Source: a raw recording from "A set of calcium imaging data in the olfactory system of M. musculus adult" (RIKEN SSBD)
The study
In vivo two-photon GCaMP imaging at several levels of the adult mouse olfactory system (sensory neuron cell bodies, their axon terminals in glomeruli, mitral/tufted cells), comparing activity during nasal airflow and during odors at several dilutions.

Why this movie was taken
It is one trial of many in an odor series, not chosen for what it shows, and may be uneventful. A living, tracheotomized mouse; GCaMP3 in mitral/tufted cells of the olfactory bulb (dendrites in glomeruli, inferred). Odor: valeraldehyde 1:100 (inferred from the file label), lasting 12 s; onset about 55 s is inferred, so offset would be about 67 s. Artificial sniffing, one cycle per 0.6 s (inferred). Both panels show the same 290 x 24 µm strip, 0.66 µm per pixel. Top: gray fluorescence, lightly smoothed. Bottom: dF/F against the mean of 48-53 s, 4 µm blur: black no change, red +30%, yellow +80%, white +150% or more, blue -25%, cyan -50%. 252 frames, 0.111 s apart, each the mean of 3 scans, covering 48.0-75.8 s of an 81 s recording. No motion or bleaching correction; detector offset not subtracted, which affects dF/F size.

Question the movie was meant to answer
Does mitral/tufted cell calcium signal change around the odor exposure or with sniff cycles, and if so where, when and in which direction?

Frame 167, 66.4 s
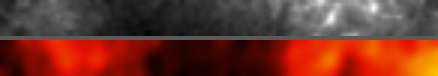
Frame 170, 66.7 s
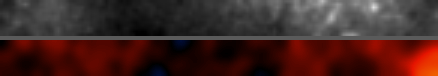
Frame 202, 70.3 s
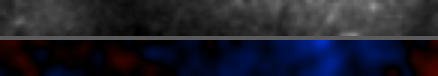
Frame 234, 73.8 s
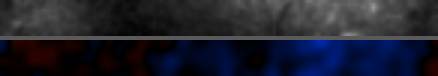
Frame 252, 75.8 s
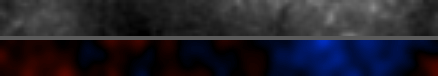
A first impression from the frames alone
Odor leaves one glomerulus with lower calcium and almost no airflow rhythm, and the rhythm returns before the mean does. Frames and notes: after the last pulse the tufts settle about 5-8% below baseline (about -7 to -12% in the dendrite). The airflow rhythm falls from about 4% each way to near zero, then regrows to about 2% by 75.8 s while the mean stays low. The dimmer glomerulus dips briefly and recovers, and the edge patch stays at or above baseline despite strong drive. The notes say repeat trials agree. Established: sensory neurons respond to airflow and adapt to odor. Inference: adapted receptor neurons may stop answering airflow, so each glomerulus would carry an after-image of the odor that masks its mechanical input. The different recovery of rhythm and mean suggests two processes, for example receptor adaptation plus inhibition or a slow optical change.

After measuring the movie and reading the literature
After an odor, one glomerulus ignores airflow
In all four repeats of one 12-second odor in one mouse, one strongly driven glomerulus (an input station of the brain's smell center) stopped following the airflow rhythm for about two seconds and stayed at lower calcium to the end of the film, while a neighbor kept following the same airflow.

What cannot be tested here comes first: there are no blank trials, other doses, receptor-terminal recordings or drug tests, so cause and site remain open. One field, one odor dose, four trials.

What is seen, in 4 of 4 trials: before odor the brighter glomerulus's mitral/tufted tufts pulse with each artificial sniff (4.2% at 1.67 Hz). After 12 s of strong odor, its calcium sits about 8% below baseline (14% in the thick dendrite), and the sniff rhythm is undetectable for about two seconds (0.17%, null 0.32%). It regrows to about half by 76 s at its old phase. The dimmer glomerulus keeps its own phase in the same frames, clearly in three trials and at reduced size in one. Airflow was therefore still running.

Could processing have made this? Averaging three scans lowers a 1.67 Hz rhythm by 6% throughout and cannot abolish it for two seconds. Smoothing and the uncorrected offset alter sizes, not presence. The 48-53 s baseline is shared by all regions, yet the edge patch rises. Registration changes nothing and a one-pixel shift fakes under 1%. Axial focus cannot be excluded as a 1-2% contributor to the slow mean. The excerpt ends before recovery.

The first reader proposed two processes because rhythm seems to return before the mean. The order holds in four of four trials but is not secure (p 0.08-0.12) and is largest in the trial that was read. A simpler account fits the bright glomerulus: the dip is largely missing airflow signal. Its size fits the measured decay (ratio 1.77-2.26, predicted 1.8-2.75), and the dF/F deficit map follows the pre-odor rhythm map in each trial (-0.83 to -0.94) and across trials.

Several measurements go against it. In absolute fluorescence the deficit follows the odor map as well, and removing resting brightness leaves only -0.24 to -0.57. The edge patch loses its weak rhythm yet rises in four of four. The dim glomerulus dips 3-7% while keeping most of its rhythm. I therefore put this account near 50%, for this glomerulus only.

Receptor adaptation is plausible: prolonged odor weakens later responses peripherally (PMC4585128). But PMC13066794, the nearest paper opened, reports persistent inverted post-odor activity in the same dendrites and argues that sensory adaptation is not enough. What is left as new is the glomerulus-specific loss and regrowth of the airflow rhythm inside such an afterimage. The probable source paper (Iwata 2017) could not be read and may show it.

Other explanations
1. Suppression inside the bulb or the cell (local inhibition, spike threshold, presynaptic GABA-B) silences the tuft: about 40%. For: PMC13066794 argues sensory adaptation alone cannot explain post-odor suppression in such dendrites; the dim glomerulus dips with rhythm kept, as added inhibition could do. Against: none in these data; not separable from receptor adaptation. 
2. A second, slower process (added inhibition, slow optical change) on top of rhythm loss: about 40%. For: rhythm ahead of mean in 4 of 4 late, dim dip without rhythm loss. Against: p=0.08-0.12; the size of the bright deficit does not require it. 
3. Airflow stopped or shifted at valve closure: under 5%. Against: dim glomerulus keeps rhythm and phase; its rhythm is reduced in one trial of four. 
4. Motion, axial focus, bleaching or blood absorption as main cause: about 7%. Against: registration changes nothing, rhythm vanishes and regrows, edge patch rises. A 1-2% contribution to the slow mean is not excluded. 
5. Sensor floor: low calcium under the steep part of GCaMP3 hides surviving input: about 20%. Against: rhythm regrows while the mean is still low. 
6. Lingering odor hiding the rhythm: under 5% in the bright glomerulus, whose mean falls; possible at the edge patch.

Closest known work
Nearest: PMC13066794 (opened by passages). Mouse mitral/tufted glomerular dendrites, awake, GCaMP6f, 5 s odors; post-odor activity is anticorrelated with the odor response and persists, called an afterimage. Same: lasting post-odor reversal. Left as new after it: which part of the signal goes missing, namely loss and regrowth of the airflow rhythm in one glomerulus with a locked neighbor, and its size match to the dip; no such analysis in the passages read. 
PMC13116878 (opened by passages): basal glomerular activity depends on nasal airflow; slow ratio imaging, no acute odor aftermath in the passages read. 
PMC4585128 (opened by passages): 30 s odor lowers later odor responses for minutes, attributed to sensory neurons; tests odor, not airflow. 
PMC8059884 (opened by passages): suppressed mitral/tufted calcium nearly always comes with reduced glutamate; responses during odor. 
PMC7378796 (opened by passages): sniff-locking of receptor and output neurons; no odor aftermath found. 
PMC6597857 (opened by passages): clean-air responses taken from late in the interval to let odor clear. 
PMC3761593 (Patterson 2013, odor afterimage) and PMC4299258 (receptor mechanosensitivity): not in the open collection. PMC8474650: no match for the words searched.

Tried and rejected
Rejected: airflow stopping or clock slip; sideways motion; whole-strip bleaching (dim glomerulus ends at or slightly above baseline). Narrowed: 'deficit follows rhythm and not odor' holds only in dF/F in the right part of the strip (odor rho 0.00 to 0.14 per trial). Across the whole strip the odor rho is -0.48 to -0.55, within the bright glomerulus -0.38 to -0.55, and in absolute fluorescence both maps correlate. Blocks are spatially smoothed and not independent, so their p values are not used. Not established: separate recovery of rhythm and mean. Gray-panel percentages were not used for sizes because the display black point inflates dim areas (gap +81% against +15%). The single-process scaling fit has no meaning for the dim glomerulus (rhythm hardly lost).

